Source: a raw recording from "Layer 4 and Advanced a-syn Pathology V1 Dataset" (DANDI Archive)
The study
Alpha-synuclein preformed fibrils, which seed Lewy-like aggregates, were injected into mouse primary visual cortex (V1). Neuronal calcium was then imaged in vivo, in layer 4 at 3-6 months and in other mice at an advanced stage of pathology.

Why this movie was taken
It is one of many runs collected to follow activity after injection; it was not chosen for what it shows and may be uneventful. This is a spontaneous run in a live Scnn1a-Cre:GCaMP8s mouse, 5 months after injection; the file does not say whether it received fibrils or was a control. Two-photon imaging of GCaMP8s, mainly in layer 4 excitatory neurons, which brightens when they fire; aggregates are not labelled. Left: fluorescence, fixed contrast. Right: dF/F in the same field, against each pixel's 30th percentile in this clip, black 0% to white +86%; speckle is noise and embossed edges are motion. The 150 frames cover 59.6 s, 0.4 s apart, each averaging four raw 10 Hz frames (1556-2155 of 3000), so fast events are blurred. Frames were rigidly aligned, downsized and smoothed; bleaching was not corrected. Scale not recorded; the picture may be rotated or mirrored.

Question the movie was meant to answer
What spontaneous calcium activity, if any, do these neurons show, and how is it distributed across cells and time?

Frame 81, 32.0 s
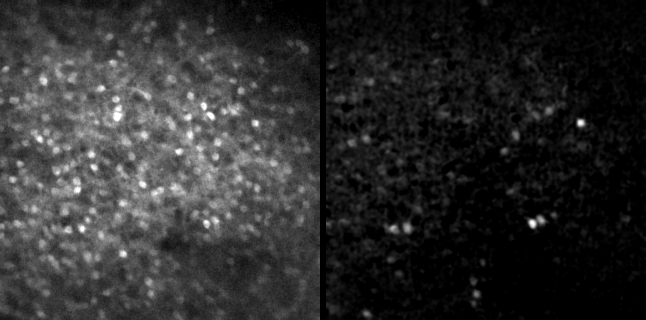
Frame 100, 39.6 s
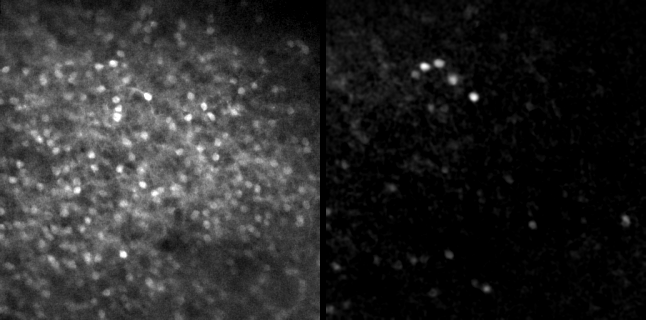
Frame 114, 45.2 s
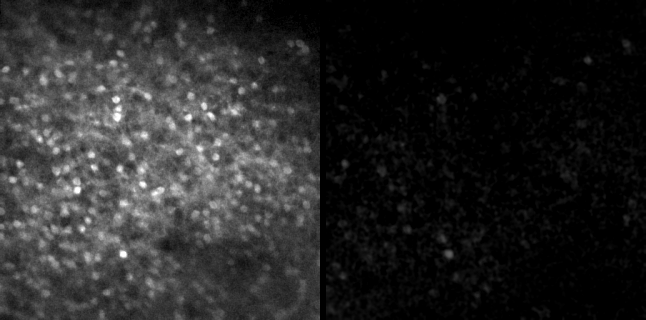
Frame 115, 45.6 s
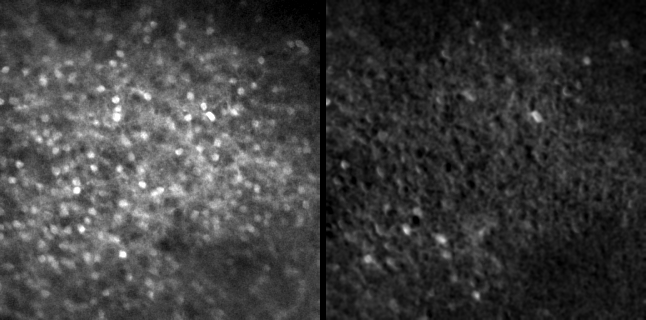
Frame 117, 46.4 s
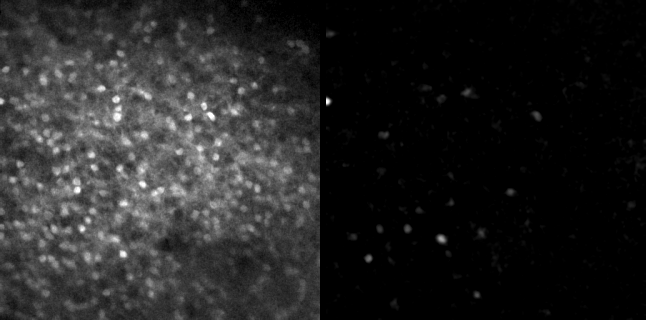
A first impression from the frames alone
Activity spreads along a short arc of neighbours over several seconds, then stays high and fades together. Frames: a diffuse local glow and the soma at one end of the arc appear at 34.0 s (frame 86). The two cells at that end dominate at 37.2 s, and those farther along are strong at 38.8 s. All remain raised to about 43 s. Established knowledge: GCaMP8s clears faster than this after brief firing. Inference: ordered recruitment with a plateau suggests slow local drive, mutual excitation or prolonged calcium entry. Independent staggered firing or light spreading between adjacent somata could mimic it.

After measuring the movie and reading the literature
Neighbouring neurons brighten together, with unclear order
For about ten seconds, five neighbouring spots in a mouse's visual cortex brightened and faded roughly together; three of them clearly started in the same 0.4-second frame, and in a second rise four of the five followed their position along the arc while the end one did not.

The deciding tests, 10 Hz onsets and repetition of the order in the full recording, could not be run. What follows rests on one event.

Seen. From 34.0 to about 45 s, five of five arc spots and one cell beside the arc brighten, while bright reference cells next to them hardly change. The signal dips between neighbours and their ratios change, so one source's spilled light does not explain the group. Measured shifts are small and shared across the field. The group is the best correlated local group in the movie, r 0.87 against 0.60 for the next, and none of 3000 circular shifts matches it, although I chose it after seeing it.

Order is mixed. The first rise at 34.0 s is clearly shared by E, D and B in one frame, weak in C, and not demonstrable in A. It coincides with the field recovering from a dip and with jumps elsewhere, which favours common input over one end igniting the other (inference). In the second rise E and D lead, then C, and B is last, in all nine settings tried; this agrees with the first reader for four of five spots. But A, at the far end, precedes C and B in all nine, sometimes by hundredths of a second over C. E is clipped, D is a blur, and the spot between them is E's own process.

The plateau is a slow decline, with peak-to-half 1.2-3.2 s; only C exceeds the movie's 90th percentile of 2.8 s, and other cells stay raised as long or longer. GCaMP8s is faster, so repeated firing is likely but unmeasured. The fade is loosely shared.

Against a special cluster: without E's process the chain is at chance level p 0.06-0.25, and coupling outside the event is weak. Near co-timed events are modestly enriched here (p 0.02 of six movies) and in none of the five others.

Could processing produce it? Averaging four raw frames hides order below 0.4 s, clipping distorts E, smoothing mixes close spots, and one plane includes blurred cells. These affect timing and cell count, not the existence of the event. The excerpt, 600 of 3000 frames, hides recurrence.

Known: spontaneous ensembles in adult V1 (PMC8376248). New: only a local, ten-second example. The source paper was not found. Cause, and any fibril link, is untested.

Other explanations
1. Chance neighbourhood of co-active cells: about 12%. For: chain p 0.06-0.25 without E's process, and 0.27-0.66 if D is dropped too, the arc then no longer being the longest chain; compact-cluster scan p 0.35. Against: r 0.87 against 0.60 for the next local group and 0 of 3000 shifts.
2. Local recurrent recruitment along the arc (first reader): about 10%. For: E/D, C, B in spatial order in the second rise, 9 of 9 settings. Against: A, at the far end, precedes C and B in 9 of 9; B, far from E, takes part in the first step in the same frame; E clipped; one event.
3. Light spilling from one bright cell: about 2% for the whole event. Against: profiles dip between neighbours (at 37.6 s E 86 to 25, C 86 to 29), and B/E changes from about 0.35 at 34.4 s to 1.0 at 37.6 s. It may explain (134,90) and part of D.
4. Local z-shift or motion: 1-2%. Against: adjacent reference cells and shifts; z not measured.
5. Fibril pathology or micro-seizure: untestable; injection status unknown, aggregates unlabelled, no electrical recording.

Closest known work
Nearest, PMC8376248 (passages read): co-active spontaneous ensembles in adult mouse V1, some stable and some transient. Same: groups of neurons co-active in spontaneous V1 activity. Differs: layer 2/3, GCaMP6, minutes-long sessions. Left as new: only one local example in mainly layer 4, lasting about ten seconds.
PMC10774145 (passages read): driving an ensemble activates cells within 30 um and suppresses farther ones. Differs: optogenetic drive; our scale is unknown.
PMC4974656 (passages read): weak spatial clustering of V1 tuning, length about 40 um. Fits shared input to neighbours; not spontaneous events.
PMC5911487 (passages read): single-cell stimulation reliably recruits under 1% of cells within about 200 um, so one cell driving the arc is unlikely. Differs: layer 2/3 followers.
PMC8643497 (passages read): fibril-seeded mice, layer 2/3 somatosensory cortex; more spontaneous activity, correlations raised only during whisking, kinetics unaltered. Differs: region, layer, seeding site.
PMC10060165 (passages read): jGCaMP8s half-decay about 0.2 s in one stimulation assay.
PMC5550430 (search abstract only, not opened): induced V1 seizures.

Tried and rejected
Left-panel amplitudes for E and C rejected (up to 86% and 59% of core pixels clipped); E clips in the dF/F panel too. First chain scan (p 0/150 at 22 px, 0.007 at 28, 0.087 at 35) set aside because it counted E's process as a cell; corrected in a check. Compact-disc scan p 0.35. First local-motion script failed, rerun. Pair correlation against distance shows no clear falloff specific to this movie. My first draft said four arc spots clearly began in one frame, with A weak; the step test narrowed this to E, D and B, with C weak and A absent. It also said the second rise does not follow position; 4 of 5 spots do. Not possible: 10 Hz onsets, the rest of the recording, following the cells across sessions.

